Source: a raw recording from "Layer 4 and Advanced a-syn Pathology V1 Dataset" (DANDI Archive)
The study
Alpha-synuclein preformed fibrils, which seed Lewy-like aggregates, were injected into mouse primary visual cortex (V1), and neuronal calcium was later imaged there in vivo: layer 4 at 3-6 months, and an advanced stage of pathology at 11-13 months.

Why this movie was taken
It is one of many runs collected to follow neuronal activity, not picked for its content. It is a spontaneous activity run in live Thy1-jRGECO1a mouse 1215, 12 months after injection; the file does not say whether this mouse got fibrils or was a control. Two-photon imaging of jRGECO1a, a red calcium indicator in excitatory neurons, brighter when they fire; it does not label aggregates. Left: fluorescence, fixed contrast. Right: same field, dF/F above each pixel's 30th percentile in the clip, black 0% to white +47%; fine speckle is noise, embossed edges are tissue motion. Excerpt of raw frames 663-1262 of 3000 (10 Hz), 4 averaged per frame: 150 frames, 0.4 s apart, 0 to 59.6 s. Rigidly aligned and smoothed in time and space, so brief events are blurred. Scale not recorded; picture may be rotated or mirrored.

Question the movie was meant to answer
What spontaneous calcium activity, if any, do excitatory neurons in this V1 field show, where and when, and is it shared between cells?

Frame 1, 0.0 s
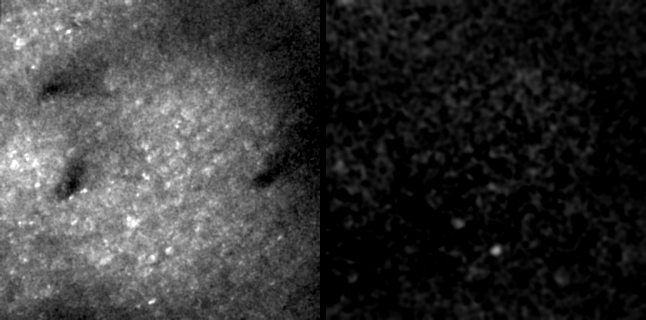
This is a patch of living mouse V1 in which excitatory neurons carry jRGECO1a. When one fires, voltage-gated channels admit calcium, which binds the sensor's calmodulin domain and brightens it; the signal then decays as calcium is pumped out, so it reports spiking indirectly. In V1 of Thy1-jRGECO1a mice it fell by half in about 0.11-0.18 s after a visual response (PMC6181368), but neighbouring 0.4 s frames are blended here, so even a short burst looks about a second long. Cell bodies sit in a haze of dendrites and axons (neuropil), while the dark elongated gaps are probably blood vessels, whose blood absorbs light and which contain no indicator. With no stimulus, firing reflects recurrent cortical and thalamic drive and the animal's arousal state. The run asks which cells fire, and whether they do so together, 12 months after injection; whether this mouse received fibrils is unknown, and aggregates are unlabelled.

At the start the network is mostly quiet. One compact body in the lower-middle of the field is clearly above its own baseline, and a second nearby is weakly raised; both coincide with bright spots in the fluorescence image, which fits small groups of active somata or processes rather than noise. The neuropil shows no shared rise. Many other bright specks have no matching dF/F, so their brightness is not evidence of firing; some may be indicator trapped in lysosomes, which happens in these lines (PMC6181368), or age-related lipofuscin.

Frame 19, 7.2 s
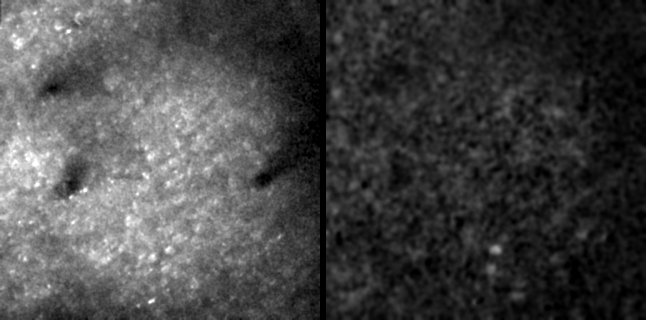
Activity recurs in a small set of neurons while the surrounding network rises and falls with it only loosely. The soma-sized body that was active at the start falls back to baseline, then brightens at about 3.6 s and again now. A close neighbour just below it brightens both times, but it also fires at 1.2-2.0 s while the first stays quiet, and it was not raised at the start. Each forms its own rounded body in the fluorescence, so these are probably two cells that sometimes share input rather than one cell's soma and dendrite. At 3.6 s a few other bodies, in mid-field and toward the far side, also lit up, then faded within about a second.

The neuropil brightens diffusely near 1.2-1.6 s, 3.6 s and now, by about 5-7% of the field's baseline, and sinks below baseline in between. The present rise is weaker over the vessels, about two-thirds of that around them, which a uniform brightness change would not produce; in mouse V1 roughly 0.6 of the neuropil signal spills into vessel lumens (PMC5519560). The focal plane stays steady, so pooled calcium in many dendrites and axons is the likeliest source, perhaps from alternating active and quiet cortical states. Coupling is partial: the 1.2 s rise includes the lower of the two cells but not the upper.

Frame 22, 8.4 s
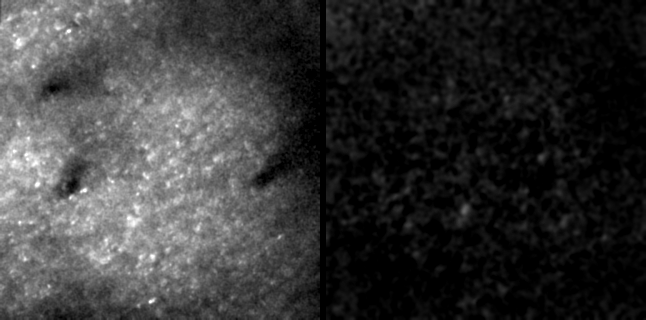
The network drops back into a quiet interval, and the active pair ends its event unevenly. The lower partner has already lost much of its rise by 7.6 s while the upper soma is at its peak; the upper fades at 8.0 s and is at baseline by 8.4 s. The upper cell probably fired longer or later. The mismatch adds to the earlier evidence that these are two cells.

The neuropil stays raised at 7.6 s, then falls across the field over the next 0.4-0.8 s. Fine structure stays in register and in focus throughout, so this is more likely the end of a shared active state than brain movement.

As the pair fades, another small body nearer mid-field brightens weakly at 8.0 s and persists at 8.4 s, over a bright cluster. It is weak, but it rises in a steady plane as the others fall, so it may be a neuron firing out of step with the pair.

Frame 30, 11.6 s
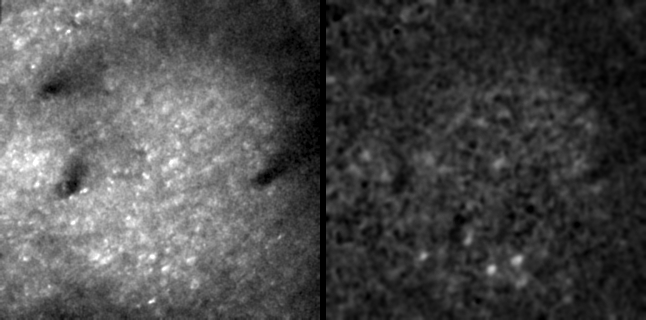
The network moves from sparse, staggered firing to a broader, more synchronous event. The tentative body near mid-field is almost gone by 8.8 s. At 9.6 s a different soma-sized body farther up the field brightens and stays raised through 10.4 s, while the neuropil on the vessel-bordered far side rises modestly. A spot in the bright mid-field cluster follows at 10.0-10.4 s. This recurrence makes real firing there more likely, though it could be a neighbouring cell.

By 11.2 s the neuropil is low again, but two well-separated bodies are raised, one in the lower field. That lower body is the lower partner of the early pair, now firing while the upper one stays quiet, further evidence that they are separate cells. At 11.6 s it is much brighter, several others join it, and the neuropil lifts across most of the field, by nearly 9%. Shared excitatory input during an active cortical state could recruit them together. The vessels rise only about half as much as the neuropil around them, which supports real calcium. However, the mid-field cluster has dimmed and dark patches adjoin some bright spots, so a small focus shift may be starting and could add to the apparent synchrony.

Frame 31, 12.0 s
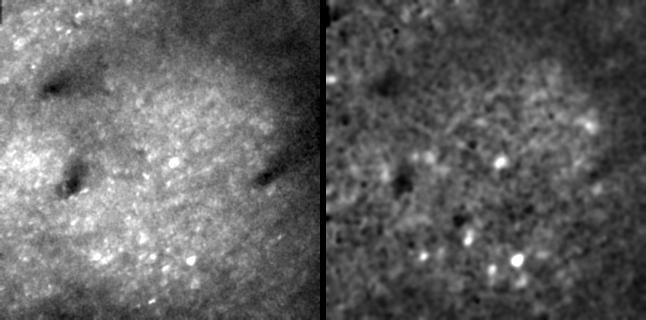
The shared event grows into the strongest coordinated rise so far, more than twice the size of the one at 7.2 s, recruiting separated neurons along with the neuropil. A mid-field soma, only moderately raised at 11.6 s, brightens sharply and now stands out as a compact body in the fluorescence image too. A lower soma intensifies at the same time, and another body lights up near the far vessel. Bursts of spikes would explain such steep rises within 0.4 s, with calcium entering faster than it is cleared. The field brightens by about 16%, and the vessels rise only about half as much as the neuropil beside them, which fits pooled dendritic and axonal calcium under common excitatory drive.

Recruitment is uneven: the lower partner of the early pair, among the brightest at 11.6 s, gains little more while the soma beside it nearly doubles, so these cells are not simply following one signal. Fine structure has changed again, and one elongated spot still lies beside a dark patch, so movement probably adds to some responses. It explains less well the strong, compact mid-field and lower somata, so the synchrony is probably largely real.

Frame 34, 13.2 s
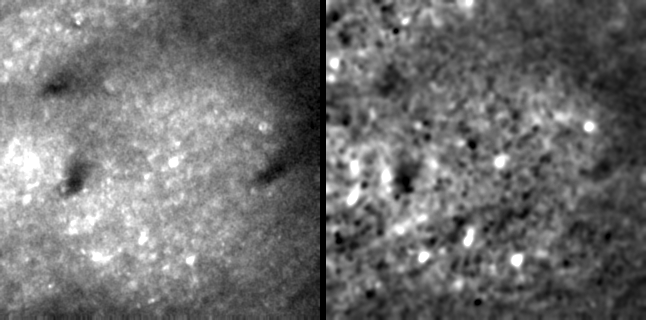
The shared event outlasts its onset in some neurons while others drop out. The mid-field and lower somata stay at or above the top of the +47% scale for the full 1.2 s, so their exact peaks are hidden. Because the sensor should decay within that time, they probably kept firing, though large bursts clear slowly. A body near the lower edge fades to about half by 12.8 s, and two small bodies beside the vessel ease more slowly after 12.4 s, so the event's end is staggered too.

The cell near the far vessel sharpens from a diffuse rise into a compact soma with a dim centre, the look of a neuron cut through its nucleus, which usually contains little of this sensor. It was raised before this change, so it may be firing, but its outline suggests the focal plane moved.

At 13.2 s many bodies around the near vessel brighten abruptly, but dark specks appear among them and the bright, steady specks elsewhere lose about half their contrast. A focus shift probably explains most of this, so I wouldn't count it as new recruitment.

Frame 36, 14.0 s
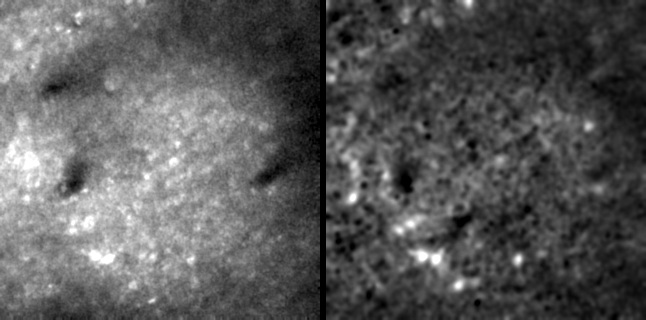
The shared event is ending cell by cell. The mid-field soma and an elongated body below it shrink at 13.6 s and drop further by 14.0 s, the elongated one from about +46% to +21%, while a soma lower down stays bright. Fine structure barely changes in the first step, so the two were probably already clearing calcium, although the larger drop coincides with the plane moving again. The persistent soma weakens more slowly and is still strongly raised at 14.0 s.

A small body nearest the lower edge, which has been rising steadily since 12.0 s, reaches its peak at 13.6-14.0 s, when a bright body above it gains an equally bright neighbour. The small body climbs against the general decline, so it is probably firing late. The neighbour appears as the plane moves and is less certain.

By 14.0 s the neuropil and near-vessel bodies drop together and the far cell loses its ring-like outline, while the bright, steady specks regain contrast. Return of the focal plane probably explains much of this, supporting the doubt about recruitment at 13.2 s, although the active state may also be ending.

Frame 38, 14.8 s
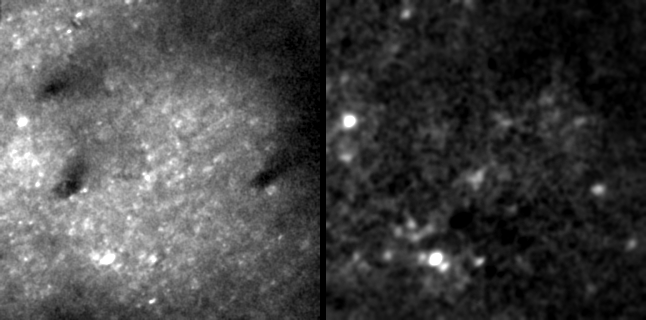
The network returns to sparse firing in separate cells as the shared event dies away. A soma on the near-vessel side, modestly raised at 14.0 s, lights up fully by 14.4 s and stays bright at 14.8 s. The focal plane is still returning in that first step, but the soma holds its brightness as the plane settles, so a burst of spikes is the likeliest cause. It starts as the neuropil falls, so this cell isn't simply following the pooled signal.

In the lower bright pair, one body fades while its neighbour stays intense, strengthening the case for separately firing structures and for real firing in that neighbour. The late body nearest the lower edge has largely faded by 14.8 s, consistent with an event of about two seconds. A small body beside the far vessel peaks at 14.4 s and persists, as does a weaker, tapered mid-field structure, possibly a soma with a proximal dendrite.

By 14.8 s fine structure is almost back to its usual state. The neuropil decline fits a waning active state, though the return of the focal plane contributes.

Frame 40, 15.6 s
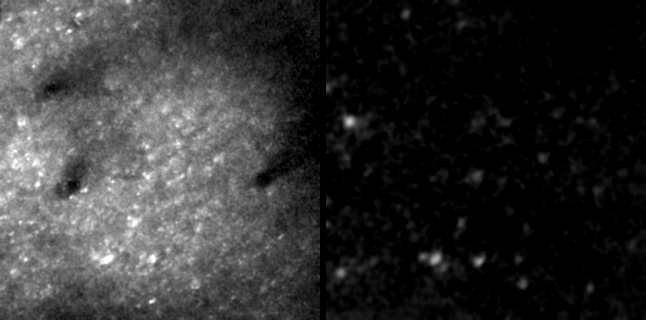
The network falls into its quietest interval since about 6 s, and most of the cells active at 14.8 s now seem to be clearing calcium rather than firing anew. By 15.2 s the neuropil has sunk and the small body beside the far vessel is much dimmer. Fine structure is steady throughout, so these declines probably mark the real end of the active state. The near-vessel soma and the bright lower soma are still strongly raised at 15.2 s, then dim clearly by 15.6 s while staying above baseline. With a sensor this fast, such lasting brightness suggests they kept firing until about 15.2 s. A smaller body beside the lower group fades much less, perhaps because it is still firing.

At 15.6 s the neuropil goes almost black with no sign of a focus change, so the drop probably reflects falling calcium in dendrites and axons. The weak new spots near the lower edge appear in a steady plane and may be slight firing, but they are close to noise.

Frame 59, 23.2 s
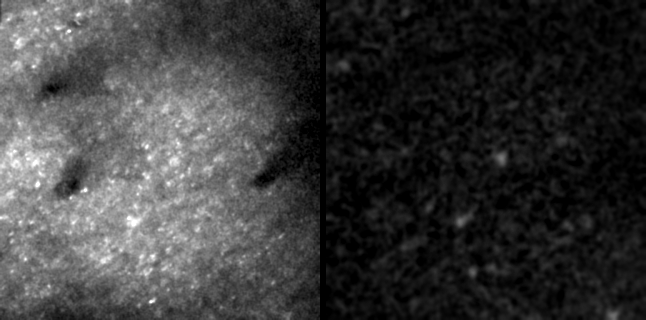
The network sinks into a deep lull, then many of the same cells refire together before activity becomes sparse again. At 16.4 s the field is about 7% below its baseline and nearly every body is dark, so the earlier calcium has been cleared. By 17.2-17.6 s about 25 separate bodies are raised and the field is 4% above baseline. Among them are the near-vessel soma (about +42%), the body beside the far vessel and the persistent lower soma of the 12 s event, while the bright lower soma of 14.8 s recovers only weakly. Residual calcium cannot explain a return from baseline in a steady plane, so shared excitatory drive probably recruited them afresh. All three fade by 18.4 s.

After that, activity is lower and more selective. A lower body peaks at 19.6 s, and a body in the bright mid-field cluster stands out at 20.8-21.2 s with two lower bodies, as the neuropil lifts again by nearly 5%. The cluster body is weak by 22.0 s, when the neuropil is low, and modestly raised again at 23.2 s with a separate body farther up, suggesting repeated brief firing.

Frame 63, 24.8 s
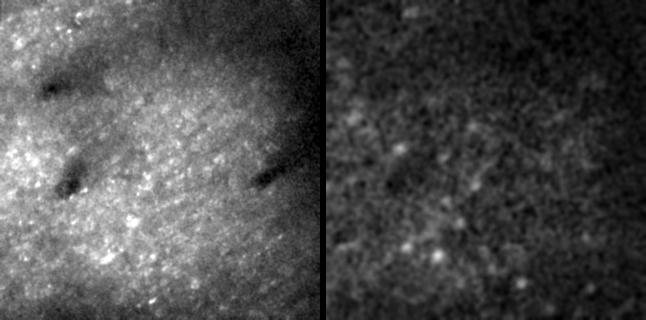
The network passes from sparse firing into a second large rise, with the active cells changing over. The mid-field cluster body, modestly raised at 23.2 s, builds through 24.0 s while the body farther up fades and the neuropil stays low. These cells can therefore fire without a field-wide active state.

By 24.4 s the neuropil lifts broadly, and a body bordering the near vessel and another in the lower field light up. Both brighten further by 24.8 s, when a neighbour of the lower one rises within 0.4 s to become the brightest body, probably through a burst of spikes. Fine structure stays in register and in focus across these steps, so shared excitatory drive is the likeliest cause. The cluster body holds near its level, dipping only slightly, so the new state adds cells to it rather than silencing it.

The field is now about 9% above baseline. The near vessel looks dark, but its own signal has risen almost as much as its surroundings, so the vessel contrast says little here; the distinct bodies are the better evidence for real activity.

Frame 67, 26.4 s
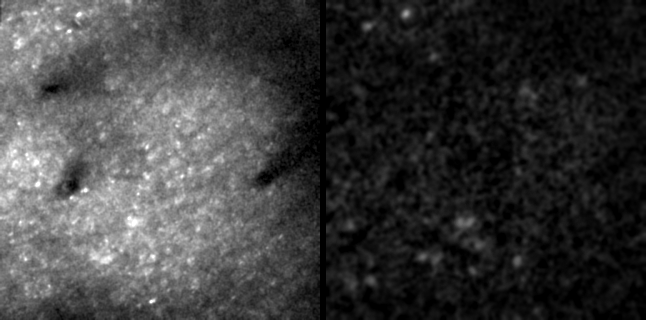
The second large event peaks and then ebbs over about 1.2 s, with neurons again dropping out at different times. At 25.2 s, with the field about 10% above baseline, the brightest lower body climbs further, mid-field and far-side bodies join, and a tapered mid-field structure strengthens along its length, as a firing soma with its proximal dendrite might. The focal plane stays steady throughout, so this is the clearest shared event so far, although the body bordering the near vessel is already fading.

By 25.6 s the brightest lower body has dimmed steeply, while a ring-like soma near the lower edge peaks and takes its place, and the mid-field cluster body brightens again. Cells thus peak at different moments within one event. The cluster body stays bright to 26.0 s while the neuropil falls, so it probably fires partly independently of the shared state. By 26.4 s it splits into two dim patches, perhaps neighbouring cells. A small body near the upper edge stays active as the neuropil subsides to a weak residue, another sign of sparse residual firing.

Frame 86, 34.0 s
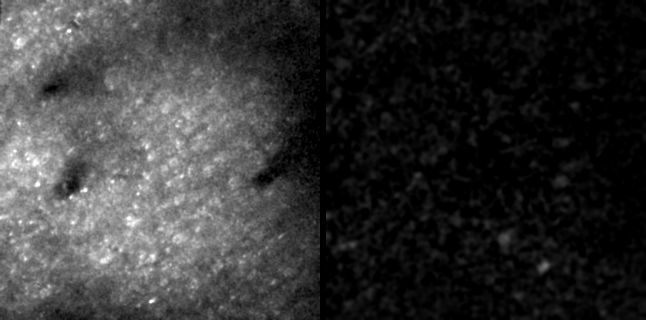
The network falls into a lull as deep as the one at 16.4 s, then recovers into a weak, patchy active state. At 27.6 s almost the whole field, including the vessels, is below its own baseline, by about 6%. The baseline is each point's 30th percentile, so black marks the lower end of ordinary activity rather than silence. The focal plane is steady and the vessels fall less than the tissue around them, so less background firing probably explains much of the drop. The thin beaded line left in the lower field could be a dendrite.

By 30.4 s the neuropil lifts mainly on the far-vessel side, where a compact body at the vessel margin brightens. That body is still raised at 31.6 s, when the neuropil lift spreads field-wide and separate mid-field and lower bodies join, consistent with modest shared drive. It brightens in a steady plane, so it is probably firing.

The active set then turns over: a body inward from the vessel stands out at 32.8 s and lingers faintly at 34.0 s, when two others are raised lower down as the neuropil sinks. Firing thus remains sparse and staggered, weaker than either large event.

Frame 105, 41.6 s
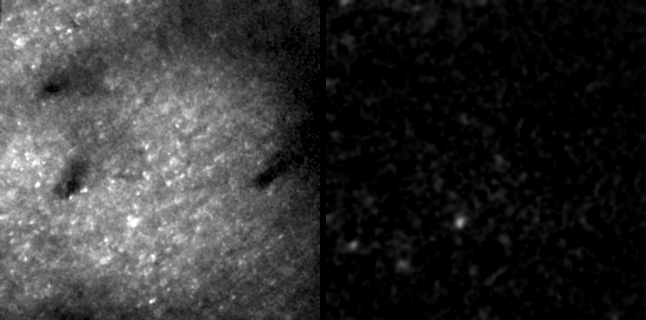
The network fires sparsely, goes nearly silent, then produces another modest broad rise, slightly smaller than the one at 31.6 s. The body inward from the far vessel, faint at 34.0 s, reaches about +37% at 34.8 s and is already fading at 35.2 s; it had sunk in between, so it fired again rather than just clearing calcium. By 36.4 s it is only faint while a separate soma-sized body beside the near vessel is active, another turnover of cells.

At 37.6 s nearly everything falls below baseline. The focal plane is steady and the vessels hardly drop, so this lull is probably a real fall in activity.

Neuropil recovers faintly by 38.8 s, mainly in the lower field and on the near-vessel side, and broadly by 40.4 s, when several well-separated lower bodies brighten, consistent with shared excitatory drive. By 41.6 s the neuropil and the brightest body have dropped away, but a weaker neighbour is rising again and the mid-field cluster body stands out. That cluster body peaks after the shared rise, so it is probably firing partly out of step with it.

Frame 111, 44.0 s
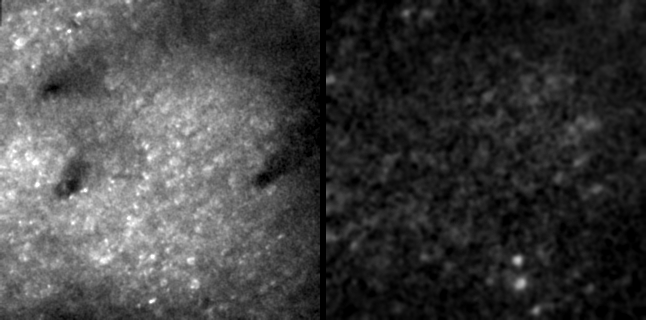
The network lapses into another quiet interval, then recruits a small local group of neurons as the neuropil recovers. The mid-field cluster body dims steeply by 42.0 s and is gone by 42.4 s, while the body on the near-vessel side brightens again to a second peak at 42.0 s before fading. Their calcium transients thus run separately, in a steady plane.

After the lull, a soma in the lower field rises faintly at 43.2 s and strongly by 43.6 s. Its neighbour just above is weaker at 43.6 s and as bright by 44.0 s, when a third body near the lower edge joins. The fluorescence shows the pair as two separate rounded bodies, the lower one with a dim centre as expected of a soma, so these are two cells firing staggered bursts, probably on shared local input. Both were also active in the 12 s event, and they are not the pair that fired in the first seconds.

The wider neuropil lift is about 5% and nearly uniform, and the vessels rise almost as much, so a general brightness change may contribute.

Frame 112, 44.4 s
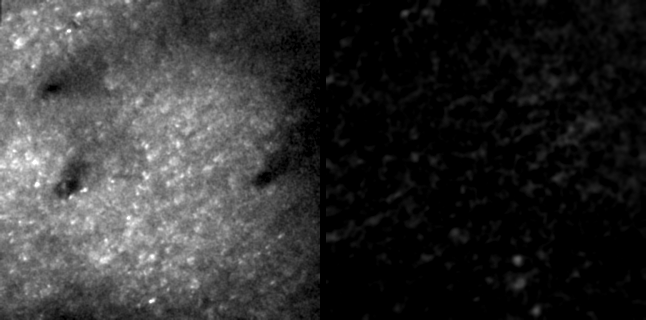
The local burst stops spreading, and the network drops abruptly towards another lull. The lower soma, which rose first, fades to a diffuse patch, while its neighbour just above, which rose later, dims but stays compact. The third body near the lower edge also remains weakly raised. This order fits staggered bursts, with the earlier cell further into clearing its calcium, and agrees with two separate somata.

The neuropil falls almost everywhere within 0.4 s, from about 5% above to about 1% below the field's baseline, leaving a faint residue toward the far vessel. Oblique streaks appear in the dF/F, the sign of a slight sideways movement, but the steady bright specks keep their sharpness. So small a displacement cannot darken the whole field, and the drop more likely reflects the end of pooled dendritic and axonal calcium, or a general brightness change. A faint double patch that appears to the side of the pair coincides with the movement and is not firm evidence of new firing.

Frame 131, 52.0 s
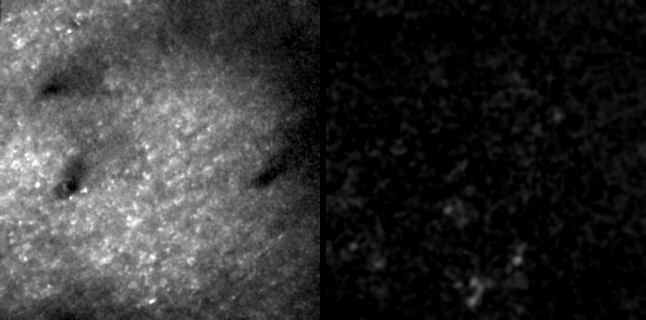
The network alternates between deep lulls and brief activity whose location changes. After its deepest lull so far, at 45.2 s, the field rebounds by 46.0-46.4 s to about 5% above baseline, with some 20 bodies raised. Among them are a mid-field soma, a body near the lower edge and a Y-shaped structure farther up, perhaps a soma with dendrites. The steady focal plane makes shared drive likely. The mid-field soma then outlasts this event: it peaks at 46.8 s as the neuropil falls and is still above baseline at 48.0 s when almost everything else is dark, so it probably kept firing on its own.

The upper member of the 44 s pair is also active at 46.8 s while its lower partner stays quiet, confirming that the two can fire separately.

The neuropil lifts again at 48.8 s, by about 4%, and by 49.6 s the residue lies mainly in the lower field around two adjacent bright bodies, suggesting local drive. At 50.8 s it is stronger on the near-vessel side: the brighter lower body has faded, its neighbour remains, and the mid-field soma has strengthened modestly again. By 52.0 s the neuropil has subsided, leaving sparse lower-field activity, including that upper pair member again.

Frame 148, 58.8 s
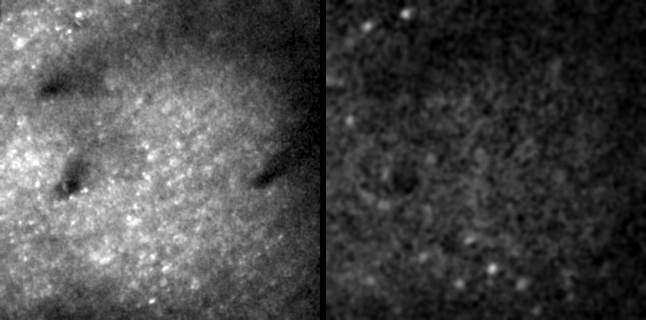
The network stays in sparse firing with one small shared rise, then enters a field-wide one. Near 54.0 s, after a dip, the field lifts by about 3% above baseline and some 15 bodies are briefly raised before falling quiet within about a second. At 55.2 s one lower mid-field body stands out against near-silent neuropil, so it probably fired largely alone. It is gone by 56.4 s, when two others are weakly raised, showing continued turnover.

A compact body near the upper edge is bright by 57.6 s, peaks near 58.0 s and is still raised at 58.8 s, when a neighbour and several separated lower bodies have joined. Among these is the lower partner of the early pair, again without the upper one. The early activity favours real firing, and shared excitatory drive may have recruited the others as the neuropil climbed to about 8% above baseline.

The near vessel looks partly dark, but its own signal rises nearly as much as its surroundings, and the fine texture begins to change at 58.8 s. A slight focus or brightness change may therefore inflate the rise, and the weaker new spots alone don't establish synchronous firing.

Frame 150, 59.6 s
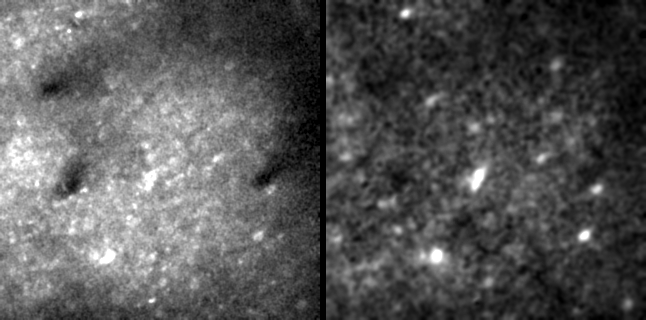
The field-wide rise develops into a strong shared event, with new neurons recruited as some of the earlier ones drop out. An elongated mid-field body, a lower body with a weaker neighbour, and two bodies at and below the far vessel begin to brighten by 59.2 s, although blending of neighbouring frames makes part of that early onset uncertain. All four main bodies are much brighter by 59.6 s and stand out in the fluorescence too. Spike bursts under common excitatory drive are the likeliest cause. The field reaches about 13% above baseline and the vessels rise clearly less than their surroundings, which makes a real active state more likely than it looked at 58.8 s.

Participation remains selective: near the upper edge the compact body that led the rise fades while its neighbour takes over, and the lower partner of the early pair, among the brightest at 58.8 s, has lost about half its signal. Fine structure changes from 59.2 s and the steady bright specks lose about a tenth of their contrast, far less than at 13.2 s, so a small focus shift may inflate the final brightness and the weaker new spots. The clip ends before these cells' decay can be seen.

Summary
Excitatory neurons in this V1 patch alternated between sparse, staggered firing and brief shared active states. Spikes admit calcium, which brightens jRGECO1a; pumps then clear it, so each event reports a recent burst. The neuropil rose and fell across the field about twenty times in the minute, mostly by 3-7% and at intervals of roughly 2-5 s, and more bodies were usually active when it was high. Three rises stood out: one building from 11.6 s, with cells dropping out one by one until about 15.6 s; one at 24.4-26 s; and one at 58.8-59.6 s, unfinished when the clip ends. A smaller one at 17.2-17.6 s followed a deep lull and recruited some of the same cells again; others recruited fewer cells, for example at 31.6, 40.4, 44.0 and 46.4 s. Between them, single cells or small groups fired. Common excitatory input probably recruits cells during shared states, while local input and each cell's excitability select the participants. A focus shift inflates the event near 13-14 s strongly and the last second slightly; elsewhere the plane was steady.

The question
The movie answers it largely. Spontaneous activity is clear: compact bodies brighten and fade, scattered across the field, with many of the clearest in its middle and lower parts. It is sometimes shared: separated somata and neuropil rise together at 12.0, 17.2-17.6, 24.4-25.6, 46.4 and 59.2-59.6 s, and those at 17, 25 and 46 s occur in a steady plane. Membership is selective and changes between events. Other firing is local or solitary, as at 19.6, 35 and 55.2 s, and a mid-field soma outlasts the 46.4 s event. The degree of synchrony at 13.2-14.0 s is unresolved, because dF/F there mixes firing with movement. Vessels brighten about two-thirds as much as the tissue beside them, which resembles known neuropil spill-over (PMC5519560), though a general brightness change could add to some weak rises. With treatment unknown, no comparison cells and aggregates unlabelled, nothing here can be attributed to alpha-synuclein.

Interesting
1. Adjacent neurons differ in how they are coupled. Two neighbouring lower bodies fire together at 3.6 and 7.2 s but only the lower one joins at 1.6, 11.6-13 and 58.8 s, and outside the focus shift their local signals are uncorrelated (about 0.02). A second pair, active together at 43.6-44.0 s, correlates better (about 0.4), yet only its upper member fires at 46.8 s. Nearby cells may draw on different inputs. Confidence is moderate that each pair is two cells, low in the cause. Test: neuropil-corrected single-cell traces over all 3000 frames and other sessions.

2. Fine structure changes noticeably only during the events near 12-14 s and at 59 s, and hardly at all during the large event at 25 s. Shared activity therefore does not need movement, though arousal or locomotion could both move the brain and activate cortex in the other two. Confidence in this pattern is moderate, in its cause low. Test: record running and pupil size alongside a calcium-insensitive structural marker.

3. Small bright specks, such as those near the lower edge, persist throughout, and most vary little while the focus is steady. They could be indicator in lysosomes, where jRGECO1a is known to accumulate without responding (PMC4846379, PMC6181368), or lipofuscin, plausible in an old mouse. Confidence that they are largely inert is moderate, in their identity low. Test: spectral or lifetime imaging, then histology for lysosomes and phosphorylated alpha-synuclein in the same tissue.

